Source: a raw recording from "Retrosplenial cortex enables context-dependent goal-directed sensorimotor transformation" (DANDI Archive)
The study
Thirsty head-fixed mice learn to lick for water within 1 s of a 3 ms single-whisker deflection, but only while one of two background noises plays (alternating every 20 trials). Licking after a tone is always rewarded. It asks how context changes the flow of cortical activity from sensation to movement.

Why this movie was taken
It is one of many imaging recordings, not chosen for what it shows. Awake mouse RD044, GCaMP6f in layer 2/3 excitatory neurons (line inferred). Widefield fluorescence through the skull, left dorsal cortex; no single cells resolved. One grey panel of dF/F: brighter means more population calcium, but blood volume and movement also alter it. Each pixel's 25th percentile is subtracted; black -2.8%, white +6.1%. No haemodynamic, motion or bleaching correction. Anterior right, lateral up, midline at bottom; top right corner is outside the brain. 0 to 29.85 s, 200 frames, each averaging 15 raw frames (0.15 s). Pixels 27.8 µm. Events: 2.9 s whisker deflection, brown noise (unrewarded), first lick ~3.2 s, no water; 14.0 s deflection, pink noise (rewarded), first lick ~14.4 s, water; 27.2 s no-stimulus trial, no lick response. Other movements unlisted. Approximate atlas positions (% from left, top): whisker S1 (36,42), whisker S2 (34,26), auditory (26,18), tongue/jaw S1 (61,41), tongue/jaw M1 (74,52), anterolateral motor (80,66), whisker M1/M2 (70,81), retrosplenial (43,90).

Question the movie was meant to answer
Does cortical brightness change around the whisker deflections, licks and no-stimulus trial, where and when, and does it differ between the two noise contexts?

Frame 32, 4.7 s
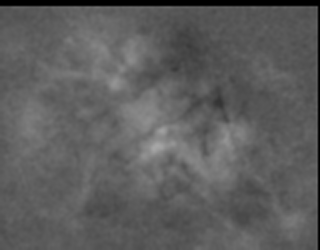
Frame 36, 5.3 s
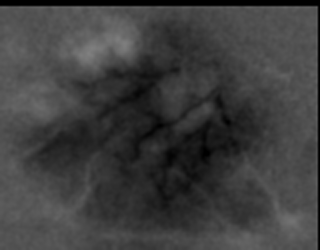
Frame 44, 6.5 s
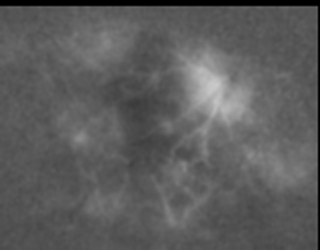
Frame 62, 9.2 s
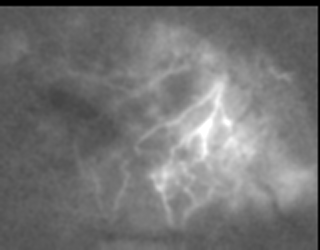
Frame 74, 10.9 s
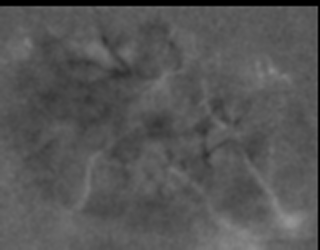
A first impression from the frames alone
The recording probably contains a brown-to-pink context switch, and the 'unlisted' activity may partly be a response to it. Established from the background: noise alternates every 20 trials, and consecutive listed trials are brown (2.9 s) and pink (14.0 s), so a block change probably falls between them. Seen: a bright lateral focus near the auditory area appears abruptly at 5.3 s with no listed event, about 2 s after the unrewarded lick. More lateral and orofacial patches follow, then a strong sensorimotor surge at 9.6-10.4 s and the clip's broadest posterolateral trough at 11-12 s. Inference: one of these could be an auditory or arousal response to the noise change. The notes treated them as spontaneous or movement. A similar lateral focus at 0.8 s, before any listed event, argues for caution. Context dynamics at the switch are closer to the study's question than two lick-contaminated trials.

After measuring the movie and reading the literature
Possible brain response to a background noise switch
The background noise must have changed during this clip, and the hearing area brightened abruptly once in that gap just before a movement, but an even larger, similar brightening occurs where no switch could be, so this recording cannot show that the noise change caused it, and the paper already reports such a response on average.

The test this finding needs, aligning brightness to noise-switch times, cannot be run: the supplied record has none. That a switch occurred is inference. One trial is labelled brown noise (2.9 s) and the next pink (14.0 s).

The activity first attached to it holds up poorly. At 5.3 s the auditory region hardly rises (0.92, 1.11, 0.65%) while the hemisphere darkens from -0.19 to -0.98%, and the focus peaks anterior to the auditory point. The 9.6-10.4 s surge coincides with edge movement. The 11-12 s trough is the clip's deepest and comes 1.5 s after that bout. Across six movies 15 of 20 bouts are followed within 3 s by bottom-decile brightness, against 10.2 expected at random times. That excess is modest: 4 of 5 here against 56% by chance, 5 of 6 in the two GFP clips, and unclear in two GCaMP clips. A post-movement, partly haemodynamic trough is the simplest account, not a proved one.

A better candidate is 9.45 s. The auditory region jumps from 0.46 to 1.91%, focally, with smaller wS2 and RSC rises and none in whisker S1, one 0.15 s frame before clear edge motion. Such a step accompanies only 1 of 9 bout starts in this mouse's two clips, so movement alone does not usually produce it. The other switch-containing clip has its largest auditory step between trials, at 12.45-12.6 s. That makes 2 of 2 switch clips with a step, none tied to a known switch time.

The contrary evidence is strong. The clip's largest auditory step is at 0.3 s (6.3 MAD against 4.2), where no switch can be, and its map resembles the 9.45 s one more than any other moment (r 0.69, next 0.40). This mouse shows five steps of at least 3 MAD in about 60 s, so about one per 11 s gap is expected. The detector gave only 2.2 MAD for a listed tone in another mouse, and I picked 9.45 s after looking. I put a switch response there at about 40%, a spontaneous or arousal event at about 50%. Averaging blurs order below 0.15 s but would not create the step.

The nearest paper opened is the source itself: it reports auditory activation within 100 ms of context transition, with slightly stronger RSC activation for W+ to W- (Figure 3-figure supplement 5A; figure not viewable). Left open is whether some transitions also trigger movement, as tones can trigger whisking twitches (PMC13326863). One event cannot answer that; noise times and face video could.

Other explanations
1) The 9.45 s step is the noise-switch response, perhaps with sound-triggered movement. For: location, abruptness, one-frame lead, agreement with the paper's average, and a step this large sits at 1 of 9 bout starts in the two RD044 clips, so movement alone rarely gives it. Against: a larger step with the most similar map at 0.3 s, where no switch can be if one falls in 2.9-14.0 s; no timestamps; tjS1/tjM1 already high at 8.5-9.3 s; 0.15 s frames. About 40%.
2) The 9.45 s step is a spontaneous or arousal/pre-movement auditory/wS2 event. For: the 0.3 s twin without edge motion, and five steps of at least 3 MAD in about 60 s of RD044 (about one per 11 s gap). Against: 8 of 9 bout starts show no such step, so a generic pre-movement event is disfavoured. About 50%.
3) An unlogged sound (spout, valve, the animal itself), possibly explaining both 0.3 and 9.45 s. Untestable; about 10%.
4) The 5.3 s focus is the switch response: about 5% (exclusive with 1 for a single switch, but it could coexist with 2 or 3).
5) Motion artefact for the auditory focus: under 5%; focal, with no edge texture at 0.3, 5.25 and 9.45 s.

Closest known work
Nearest: PMC13313688 (opened): same task and dataset; auditory activation within 100 ms at context transitions, averaged; here one transition of unknown time at 0.15 s resolution. Left as new: only the unproved suggestion that one transition may also have triggered movement. PMC13326863 (opened): spontaneous and tone-triggered whisking twitches both occur, and some auditory cortex neurons are modulated by spontaneous whisking; differs in using tones and single cells. PMC12119086 (opened, passages): GFP signals change with movement through haemodynamic occlusion; same confound, not this task. PMC11330528 (opened, passages): widefield prediction-error signals at block transitions; its switch is uncued, inferred from a missing odour. PMC7758730 (abstract opening only): global cortical state changes with task engagement.

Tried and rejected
Noise timestamps: absent from the supplied record; no raw NWB or code access. Tone positive control: in 657 the listed 13.0 s tone gives only 1.5-2.2 MAD in the focal detector, below 3 MAD, because broad lick-related activity follows at once; the detector is not a proven sound detector, and its silence elsewhere is weak evidence. Tone map: weak at 13.05 s, swamped at 13.2 s; lateral maximum at (31%,24%). Timing before the next trial (2.6, 4.55, 2.55 s) suggested a pre-trial sound, but no step of at least 3 MAD precedes the 27.2 or 28.8 s trials.
Processing: 15-frame averaging cannot create a focal step but blurs onset order within 0.15 s. Percentile subtraction is a constant offset per pixel and cannot create events. Black clipping can understate troughs. The short excerpt, cut 2.9 s before a trial, leaves the cause of the 0.3 s event outside view. Choosing the 9.45 s step after inspecting the gap favours it.

